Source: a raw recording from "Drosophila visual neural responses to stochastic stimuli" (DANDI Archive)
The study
The authors alter single cell types in the fly's motion-detection circuit, mostly through ion channel expression, and ask how the timing of their signals affects speed tuning in the direction-selective cells T4 (light edges) and T5 (dark edges). T4 receives excitation from Mi1 and Tm3 and inhibition from Mi4 and the amacrine cell CT1.

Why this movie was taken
It is one of many recordings across manipulated and control flies, not chosen for what it shows. This living female has CT1 synapses blocked by tetanus toxin. T4 and T5 in the optic lobe express GCaMP6f (brighter when calcium rises), imaged by two-photon at 930 nm. Left: fluorescence, fixed contrast. Right: dF/F against each pixel's 25th percentile in this clip, -37.7% (black) to +209.7% (white). First 780 of 12762 raw frames, four averaged per frame, about 0.31 s apart, 0 to 59.69 s (assuming 13 Hz; a header says 3 Hz). Visual stimuli were used, but their timing and content here are not stored. Scale not recorded; orientation may be rotated or mirrored. Motion correction can leave black margins and jumps; 25 raw frames were moved back, their lost parts left black. Horizontal stripes or uniform flicker are probably stray stimulus light. Bleaching is uncorrected.

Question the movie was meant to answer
With CT1 output blocked, does calcium in T4 and T5 change during the visual session, and if so where and when?

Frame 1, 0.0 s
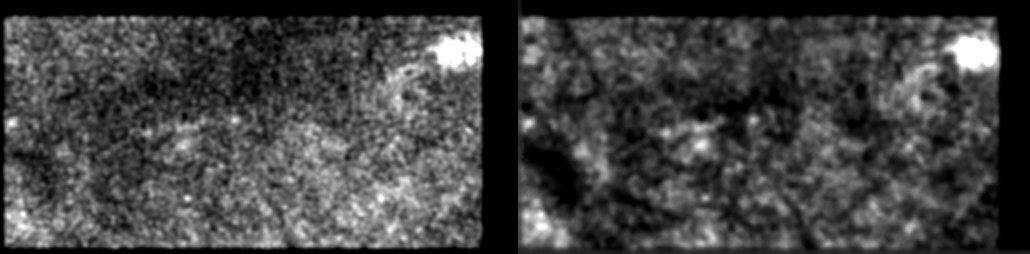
T4 and T5 are the fly's first direction-selective neurons for light and dark edges. T4 dendrites lie in the innermost medulla and T5 dendrites in the outer lobula. Both send axons to the lobula plate, where four layers each carry one preferred direction. Normally, excitation and delayed inhibition from neighbouring points of the eye arrive in a sequence that favours one direction. CT1, a single wide-field cell, works as independent units, one per column, in both neuropils [PMC7069908], is GABAergic, and serves the null side of T4 and T5 dendrites. Tetanus toxin cleaves synaptobrevin and so should stop that release, while Mi4 can still inhibit T4. The experiment asks how losing CT1 changes T4 and T5 activity.

At this first moment, one compact cluster of processes at the edge of the tissue probably has raised calcium. It reaches the top of the dF/F scale, but the tissue lies about 6% of the field width from its usual place, so that value compares the cluster with the wrong resting level. Against the same processes at rest, its core is still at least about 1.7 times as bright in raw fluorescence, a lower bound because the display saturates. Its lumpy outline suggests several neighbouring terminals or dendrites, though layer and cell type cannot be assigned. At the opposite edge a raised patch lies next to a hollow below baseline, as displaced tissue would give. Whether a stimulus or spontaneous firing drives the cluster cannot be told from one frame.

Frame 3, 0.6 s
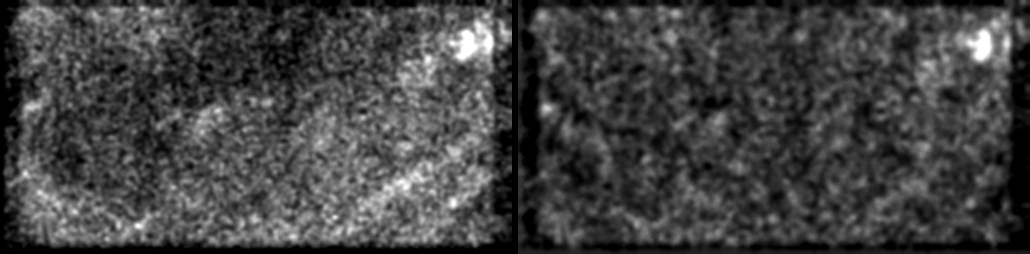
The bright cluster of T4/T5 processes stays active but probably passes a brief calcium peak. Its saturated area first widens, and a strand of neighbouring neuropil running inward from it also brightens; by 0.6 s the strand has faded and only a smaller core reaches the top of the scale. A rise and fall within about half a second fits GCaMP6f following a short burst of input, visual or spontaneous, to several adjacent columns. The drop is uncertain, though, because the tissue shifts at the same time and its ragged margins suggest that displaced raw frames were averaged, which would also dim a small bright spot.

The other neuropil shows no clear response: its dF/F becomes more uniform, and the dark hollow near the opposite edge largely fills in. The raised patch noted there at 0.0 s was therefore probably displacement, at least in part. No effect of losing CT1 can be read from this interval.

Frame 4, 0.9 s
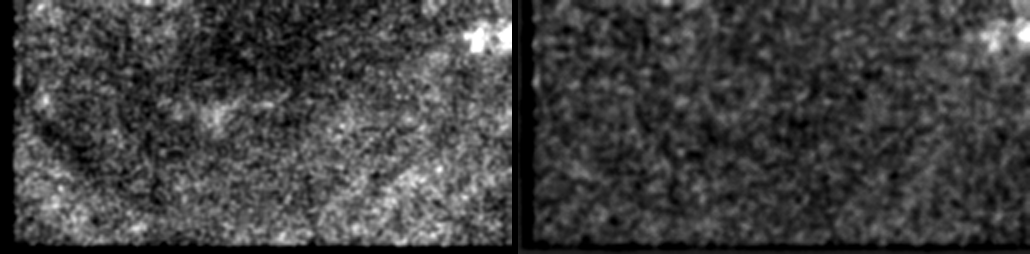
The bright T4/T5 cluster stays active as the tissue returns to its usual place. With the margin back in view, the cluster is almost as bright in raw fluorescence as at 0.6 s and about 1.6 times as bright as the same processes at rest, with its core still at the display limit. Displacement had therefore exaggerated the dF/F at 0.0 s and 0.6 s without creating the signal: calcium here is raised, and most of the drop in dF/F comes from the processes lying again over their own brighter baseline.

Activity that stays high for most of a second is longer than one short GCaMP6f transient, so these terminals or dendrites are probably still receiving input.

A neighbouring spot at the very edge now reaches the top of dF/F. It may be active, or its baseline may be low because that strip is sometimes lost. The other neuropil is nearly uniform, with no coordinated response, so CT1's absence still shows no readable effect.

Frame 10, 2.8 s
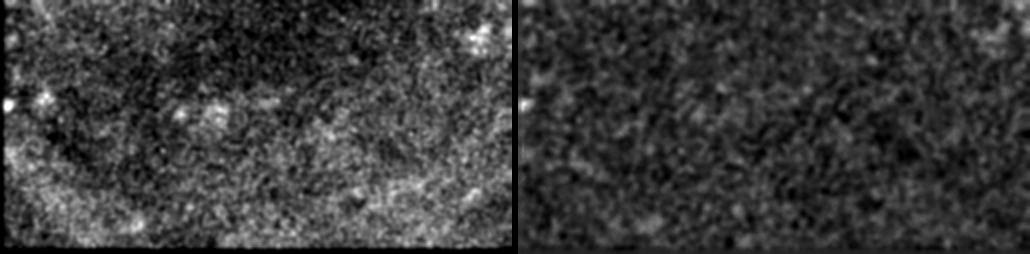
Calcium in the bright T4/T5 cluster falls steadily toward rest. The decline runs through the whole interval rather than starting late: about three quarters of the cluster's raw fluorescence above rest is lost between 0.9 and 2.8 s, and the saturated core shrinks until almost none remains. By 2.8 s the cluster is only slightly above the surrounding neuropil. The neighbouring edge spot fades over the same period. The central patch of processes holds its place and brightness, so bleaching or sideways movement explains this poorly, though a local shift in focus remains possible.

GCaMP6f itself usually decays within a few hundred milliseconds, so a decline lasting one to two seconds suggests that input to these processes waned gradually or calcium cleared slowly. Lost CT1 inhibition could prolong such activity, but no control is shown here.

A spot at the opposite margin is bright at 2.8 s, but it flickers as that edge comes into view. The rest of the neuropil shows no coordinated response.

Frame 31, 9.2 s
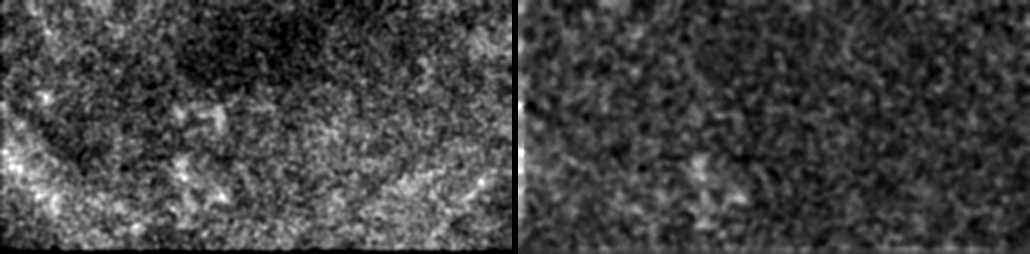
A second, separate group of T4/T5 processes becomes active at the end of this interval, as the visual stimulus probably changes. From 2.8 to 8.0 s the neuropil stays near baseline, and the earlier bright cluster finishes fading, mostly by about 5 s. From about 8 s the whole field, even the dark hollow, begins to brighten faintly; stray light from the fly's display would do this, and a control fly of the same dataset brightens in the same seconds. Then, between 8.6 and 9.2 s, several lumps of neighbouring neuropil beside the central patch rise well above that general lift, in both raw fluorescence and dF/F. The central patch keeps its place and sharpness, so movement or refocusing explains this poorly.

The confined, lumpy pattern suggests that terminals or dendrites of a few neighbouring columns receive input together. If the growing light is a bright edge entering the display, light-sensitive T4 is the likelier cell type, but this is a guess. The nearby marginal band also looks brighter, though that edge has just returned to view, so its rise is less secure. Activity is local with CT1 blocked; whether its size or timing is altered needs matched control flies.

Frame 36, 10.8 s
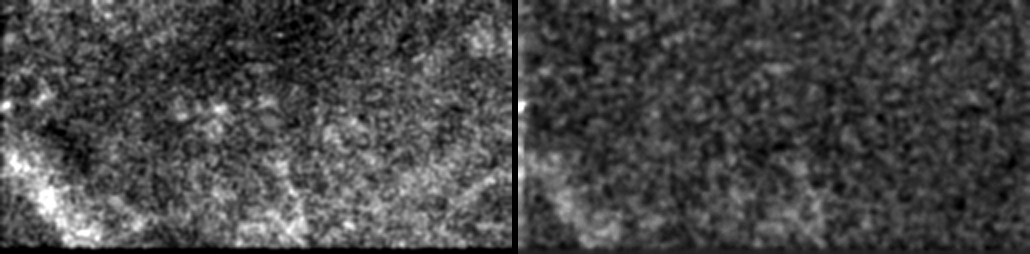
Activity passes from one set of T4/T5 processes to the next while the stimulus light grows. The lumps beside the central patch stay raised through 9.5 s, shrink from 9.8 s and have mostly faded by 10.5 s. A weaker rise then appears progressively farther from the marginal band, and by 10.8 s a fresh, branching patch is brighter in both raw fluorescence and dF/F. In the band, activity spreads along its length: the end that rose first is strongest at 10.2 s, while the far end is still climbing at 10.8 s. The central patch and the streaks near the opposite margin keep their place and contrast, so neither displacement nor focus drift readily explains these shifts.

The dark hollow and the quiet neuropil brighten by a similar amount, as scattered stimulus light would, so a visual cause is now more likely than spontaneous activity. Because optic-lobe columns map neighbouring points of the eye, a bright edge crossing the visual field could activate them in turn, perhaps in two layers at once.

The band's persistence makes the rise I doubted at 9.2 s more credible. Without CT1 output, these processes can still be activated locally and in sequence; whether their direction selectivity or timing is altered cannot be read here.

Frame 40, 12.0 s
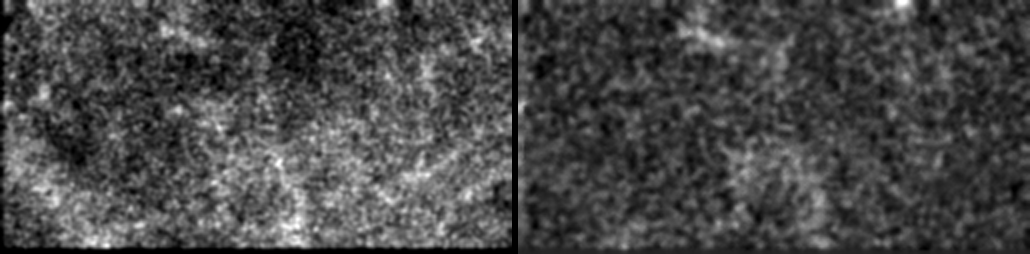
Activity runs off the end of the marginal band while the branching T4/T5 processes stay active. By 11.1 s the band's first-active end has dropped sharply while its far end is at its highest, and by 12.0 s only that far end remains modestly raised: the wave that entered at 9.2 s takes about a second to travel the band. At 11.4 s the branching patch resolves into a thin, hooked process, probably one neurite or a few bundled together. By 12.0 s the rise spreads in an arch through neighbouring neuropil, as if adjacent branches were recruited, with little loss of overall strength.

A short strand and a spot at the opposite margin brighten abruptly at 12.0 s. The central patch and the resting-bright streaks keep their contrast and place in that frame, so a focus shift is not the easy explanation, and new calcium activity there is probable.

The field-wide stimulus light keeps growing until about 12 s. The onward passage proposed at 10.8 s is therefore supported for the band, while the branching group lingers. A bright edge reaching successive columns would explain this. CT1's contribution remains unreadable.

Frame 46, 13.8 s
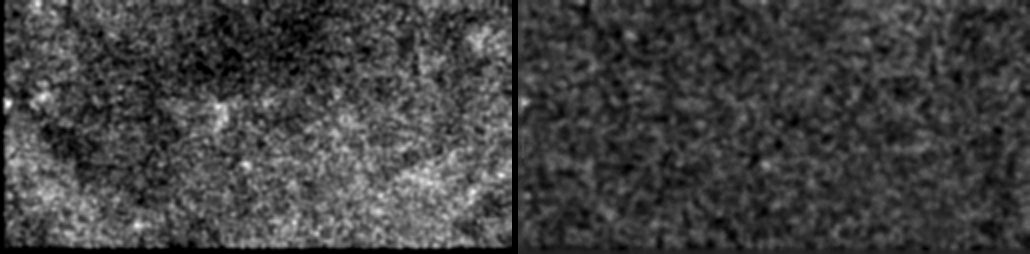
Calcium in the active T4/T5 processes falls back to baseline, and the neuropil then stays quiet. At 12.3 s the strand near the opposite margin is still bright, while the arch has shrunk to a few spots along one side, so its processes do not all fall silent together. By 12.6 s both regions are mostly faded in dF/F and the strand has dimmed in raw fluorescence; from 12.9 s neither stands out above the noise.

A drop within a few tenths of a second fits GCaMP6f decay after input stops. Two separate regions fade almost together just as the field-wide stimulus light stops growing, so the moving or changing part of the stimulus has probably ended. The central patch keeps its place and contrast throughout, so a return of focus is not needed to explain the loss. The strand's persistence into a second frame makes it less likely to be a one-frame artefact.

Without CT1 output, these processes can still return to rest. Mi4 inhibition may help in T4, but whether recovery is slowed needs controls.

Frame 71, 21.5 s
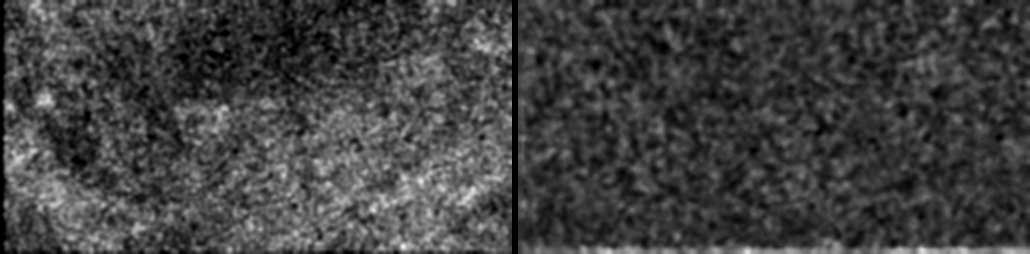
The T4/T5 processes stay near their low level for almost eight seconds, with no clear new calcium response. The regions active between 9 and 12 s remain quiet in dF/F, and the central patch keeps its place with only small changes in sharpness, so a large movement is unlikely to be hiding sustained activity there.

The stray stimulus light stays steady at its new, higher level. T4 and T5 respond to moving or changing contrast, so a constant bright scene should leave them quiet, and this silence is what working motion detectors would show.

One small spot at the tissue margin stays modestly raised through much of the interval and is gone by 21.5 s. It could be a terminal with lingering calcium, but it lies where tissue slips in and out of view. The bright strip along another margin at 21.5 s is probably displacement too, since the neuropil just inside it does not change.

Losing CT1 output therefore does not leave these cells firing in continual large bursts under steady light. A steadily raised resting calcium would be invisible, because dF/F is measured against each pixel's own low level.

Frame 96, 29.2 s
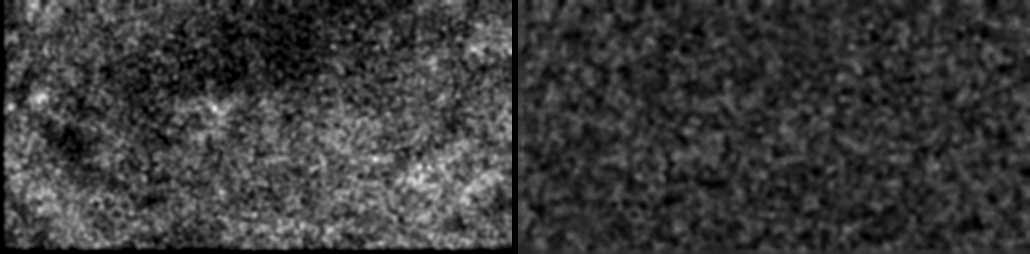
A small group of T4/T5 processes at the tissue margin probably becomes active for about three seconds, ending the long quiet period. Nothing stands out at 24.0 s, but a compact spot appears by 24.3 s, is strongest at 24.9 s with a weaker lumpy trail running inward, lingers as a haze to about 27 s and is at baseline by 28.3 s. The tissue hardly shifts sideways and the streaks keep their contrast, although the central patch dims in the single frame at 25.2 s; because the spot lies at the very edge, a slight slip could still expose a brighter process.

The stray stimulus light falls during this event, from its bright plateau to its earlier low level between about 24.5 and 27 s. Brief input to a few columns from darkening is therefore the likelier cause, and T5, which signals dark edges, is the natural candidate, though this is not identified here.

The bright strip seen at 21.5 s disappears as that edge goes black, supporting displacement. The rest of the neuropil stays quiet: even without CT1 output, activity remains sparse and local.

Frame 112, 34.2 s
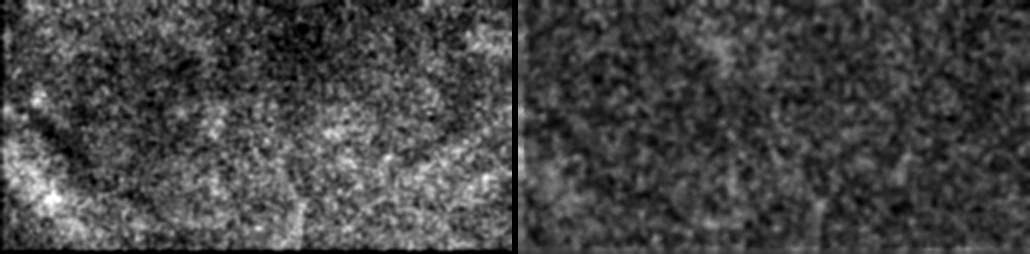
The T4/T5 processes stay at rest for about four more seconds, until at least 33.2 s, and then several separate parts of the neuropil change together by 34.2 s. The marginal band that was active near 10 s brightens again, beginning at about 33.8 s at the same end as before. A thin strand appears where the hooked process was seen at 11.4 s, with faint patches around it.

From about 33 s the stray stimulus light rises again across the whole field, filling in part of the usually dark region, so scattered, simultaneous change most likely reflects a stimulus reaching many columns. A focus shift is a weaker explanation: the central patch and the resting-bright streaks keep their place and contrast in the same frame. The return of the same structures as the light rises a second time suggests that the same T4/T5 processes are being driven again, probably by a light edge.

The quiet stretch, under steady low light, again shows that blocking CT1 output does not cause continual large bursts here.

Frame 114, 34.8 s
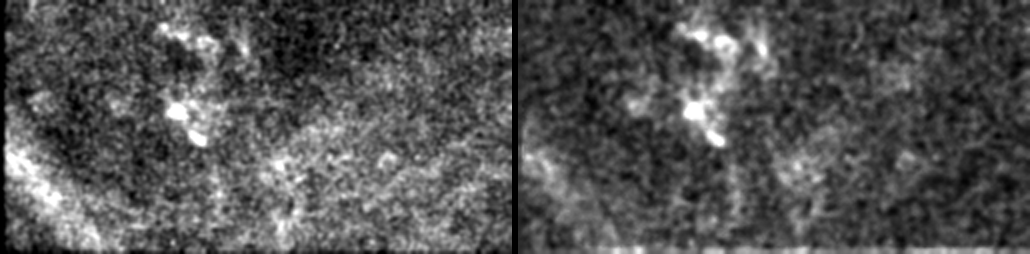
Two neighbouring groups of T4/T5 processes become strongly active one after the other, the largest local rise since the first seconds. A faint haze at 34.2 s becomes an elongated band with a neighbouring lump at 34.5 s, in nearly the same pattern as the strand that lit near this margin at 12.0 s. By 34.8 s that group has resolved into brighter beads, and two compact spots beside the central patch, barely raised one frame earlier, reach the top of dF/F, about threefold over their low level. A weaker trail joins the groups, so they may be terminals or dendrites of adjacent columns. The branching region where the thin strand appeared at 34.2 s also strengthens, and the marginal band spreads along its length.

All this happens while the field-wide stimulus light climbs fast, and GCaMP6f can rise this quickly after a burst of input, so a light edge reaching successive columns is the likeliest cause. The tissue stays within about 1% of the field width of its usual place. The streaks lose some contrast at 34.8 s, so a brief focus change may contribute to the sharpening.

These cells can respond strongly without CT1 output; whether they do so abnormally needs controls.

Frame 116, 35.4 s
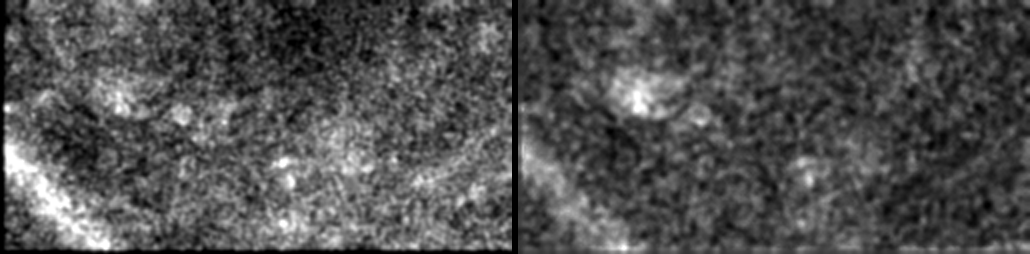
Activity moves on through neighbouring T4/T5 processes. At 35.1 s the beads have given way to thin curved strands, probably neurites, while one compact spot stays at the top of dF/F and its partner narrows into a short process. A neighbouring diffuse patch is already raised, and by 35.4 s it has gained a bright core and become the strongest site, just as the spot fades to a faint ring and the strands go. The branching region peaks at 35.1 s, and the marginal band is now raised along its whole length.

One site rising as its neighbour falls suits a stimulus passing from column to column, and the stimulus light is near its highest in these frames. Tissue sliding through the focal plane is a weaker explanation, because the streaks near the opposite margin have their usual contrast and the tissue stays within about 1% of the field width of its place. Still, GCaMP6f decay alone should not change a structure's shape so completely, so some local change in depth may add to it. The ring could be a swollen process or a small cell body.

CT1's contribution remains unreadable.

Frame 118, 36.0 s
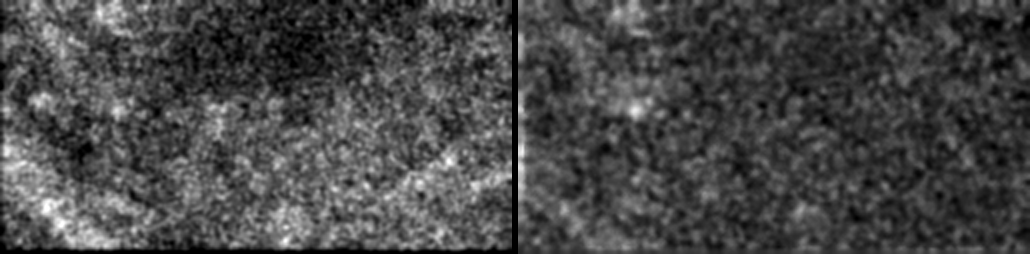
The T4/T5 processes are mostly settling back toward rest, most simply by calcium decay. The diffuse patch that rose last loses strength by 35.7 s, and by 36.0 s only a small core is clearly raised above a faint haze. Because that core stays in nearly the same place while its surroundings fade, it is good evidence for real calcium. The patch loses about half its dF/F in 0.6 s, which suits GCaMP6f after a brief local input.

The ring and the pair of small spots farther along are gone by 35.7 s, and the marginal band dims in both raw fluorescence and dF/F, mostly by 36.0 s. The overall field brightness drops back from its peak over the same frames. Such widespread loss suggests that a shared input ended. Tissue returning to its usual depth is less likely, because the thin streaks near the opposite margin keep the same contrast throughout, with almost no dF/F.

A new patch at another margin rises at 36.0 s, too recently to interpret. Even without CT1 output, this activity does not persist strongly.

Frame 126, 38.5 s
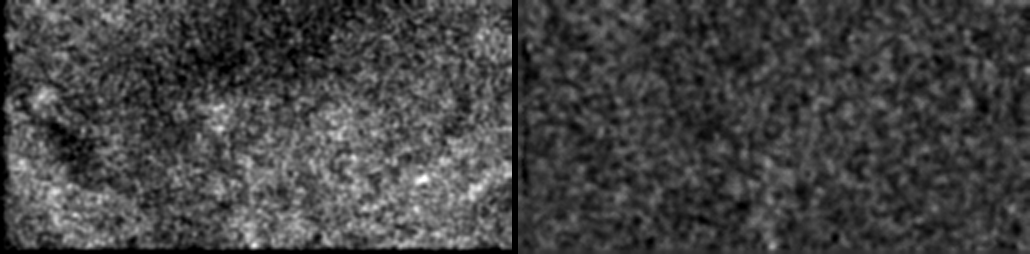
The T4/T5 processes finish returning to rest, but not all together. The small core I favoured as real calcium is smaller at 36.3 s and gone by 36.9 s. The patch that had just appeared at the other margin first strengthens, peaking at 36.3 to 36.6 s as the core beside it fades; it is still bright in raw fluorescence and dF/F at 36.9 s, faint at 37.2 s and lost in the noise by about 37.5 s. A weak spot between them shows clearly only at 36.3 s, too briefly to prove that activity spread from one to the other, though the order fits a stimulus reaching one more group of columns.

Neighbouring processes peaking and fading at different times suits separate local inputs ending in turn, with GCaMP6f decay following each. The central patch and streaks have their usual contrast throughout, so returning focus is not needed.

By 38.2 to 38.5 s the neuropil is nearly uniform in dF/F, while the stray stimulus light stays at its higher level. Even without CT1 output, this episode ends within about four seconds; whether its recovery is slowed needs controls.

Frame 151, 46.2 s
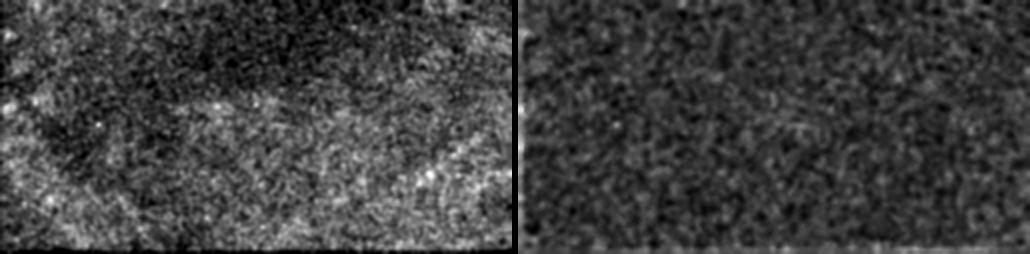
The T4/T5 processes stay at rest for nearly eight seconds, with no clear calcium response in any of the regions that were active between 34 and 38 s. The central patch and the thin streaks near the opposite margin remain visible in raw fluorescence without a matching dF/F rise, so these structures are probably bright at rest, perhaps because GCaMP6f-filled processes are densely packed there. A faint haze near the central patch at 44.9 and 46.2 s is barely above the noise and too weak to count as activity.

The strip along one edge that brightens in dF/F from about 40.9 s is probably slow tissue drift: that edge was black at 38.5 s, and the neuropil just inside it does not change with it.

The stray stimulus light stays steady and high, as it did between 14 and 21 s, when the neuropil was also quiet. A bright but unchanging scene therefore seems not to drive these cells, and the activity between 34 and 38 s belonged to the change itself. Smaller shifts in resting calcium, or in responses to motion, cannot be judged here.

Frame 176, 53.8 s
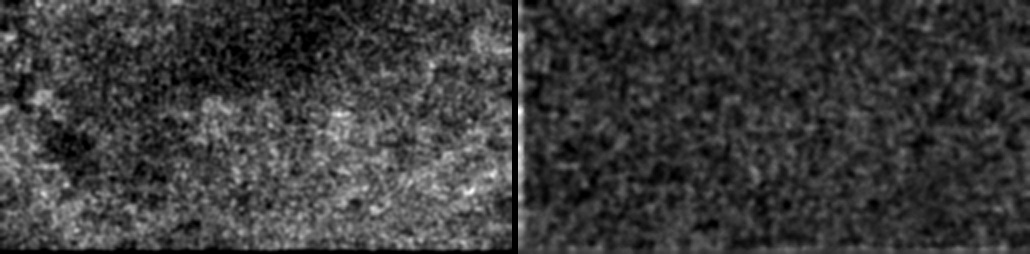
Two sets of T4/T5 processes probably have a brief calcium rise near 48 s, and otherwise the neuropil stays at rest. From 47.4 to 48.3 s a compact, lumpy patch at the tissue margin, beside the dark hollow, brightens in both raw fluorescence and dF/F. At the same time a long, thin process brightens on the far side of the central patch: an oblique streak at 47.7 s, and by 48.0 s a line that runs from near the patch across to the opposite margin, probably one neurite or a bundle. Both are mostly gone by 48.6 s. The streaks and the central patch stay close to their usual place and contrast, so a small focus change is possible but not required. Loss within about a second suits GCaMP6f after short input.

The stray stimulus light begins to fall at about this time and reaches its low level by 51.5 s. Darkening is thus a likely cause, and T5 a likely but unproven responder.

A glow elsewhere at 48.9 s and one near the first margin at 51.4 s are too weak and brief to be secure. The thin bright strip at another edge vanishes when that edge goes black at 49.8 s, again pointing to displacement.

By 53.8 s dF/F is nearly uniform under steady low light. Without CT1 output, activity here remains sparse and ends quickly.

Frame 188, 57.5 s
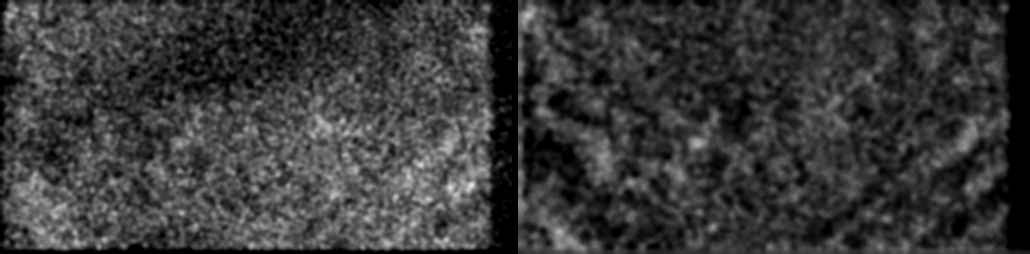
The T4/T5 processes remain at rest for about three more seconds. The abrupt pattern at 57.5 s is probably tissue movement, not calcium. Through 56.9 s dF/F is uniformly low, while the central patch and the resting-bright streaks near the opposite margin stay recognisable in raw fluorescence.

At 57.5 s one edge goes black, and raised and lowered dF/F appear side by side across the neuropil. The usual hollow gains signal as neighbouring tissue moves over it, while the usual site of the central patch darkens and a modest spot appears beside it. Raw fluorescence becomes blurrier without growing clearly brighter. Synchronous input should mainly raise calcium, whereas these paired gains and losses suit displaced structures, perhaps with a focus change; a small calcium rise could still be hidden.

The thin edge strip fades by 56.9 s while the tissue just inside stays unchanged, again suggesting slow drift. Even without CT1 output, this period shows no secure T4/T5 response.

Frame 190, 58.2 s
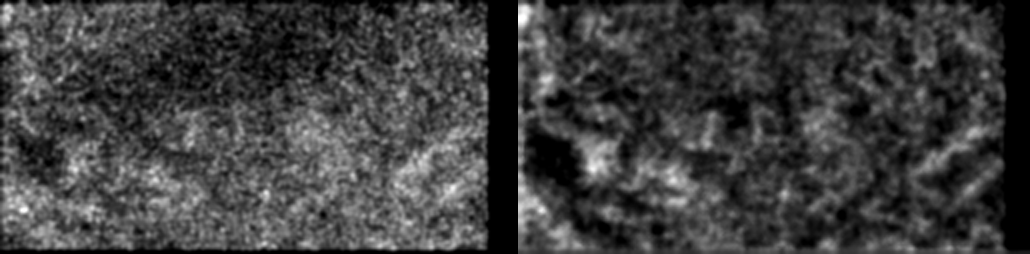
The T4/T5 neuropil is displaced, and a smaller calcium rise is building within it. The tissue has shifted sideways by about 5% of the field width. Beside one margin, an area falls well below its usual level and darkens further from 57.5 to 58.2 s; processes already near rest are unlikely to lose that much calcium in one sharply bounded area, so a dim gap has moved in where labelled neuropil usually lies.

Near the opposite margin, two thin parallel processes now show raised dF/F. They are the streaks seen earlier with little dF/F, moved off their usual place, and not newly active.

The lumps beside the gap are the best candidates for real activity. Compared with the same tissue in its usual place, they are near rest at 57.5 s and about 15% brighter than the quiet neuropil by 58.2 s. The field-wide stimulus light also begins to rise in these frames, as it did before the earlier activity at 9 and 34 s, so a visual response is plausible, although the fly may have moved at the same moment. No effect of losing CT1 can be read.

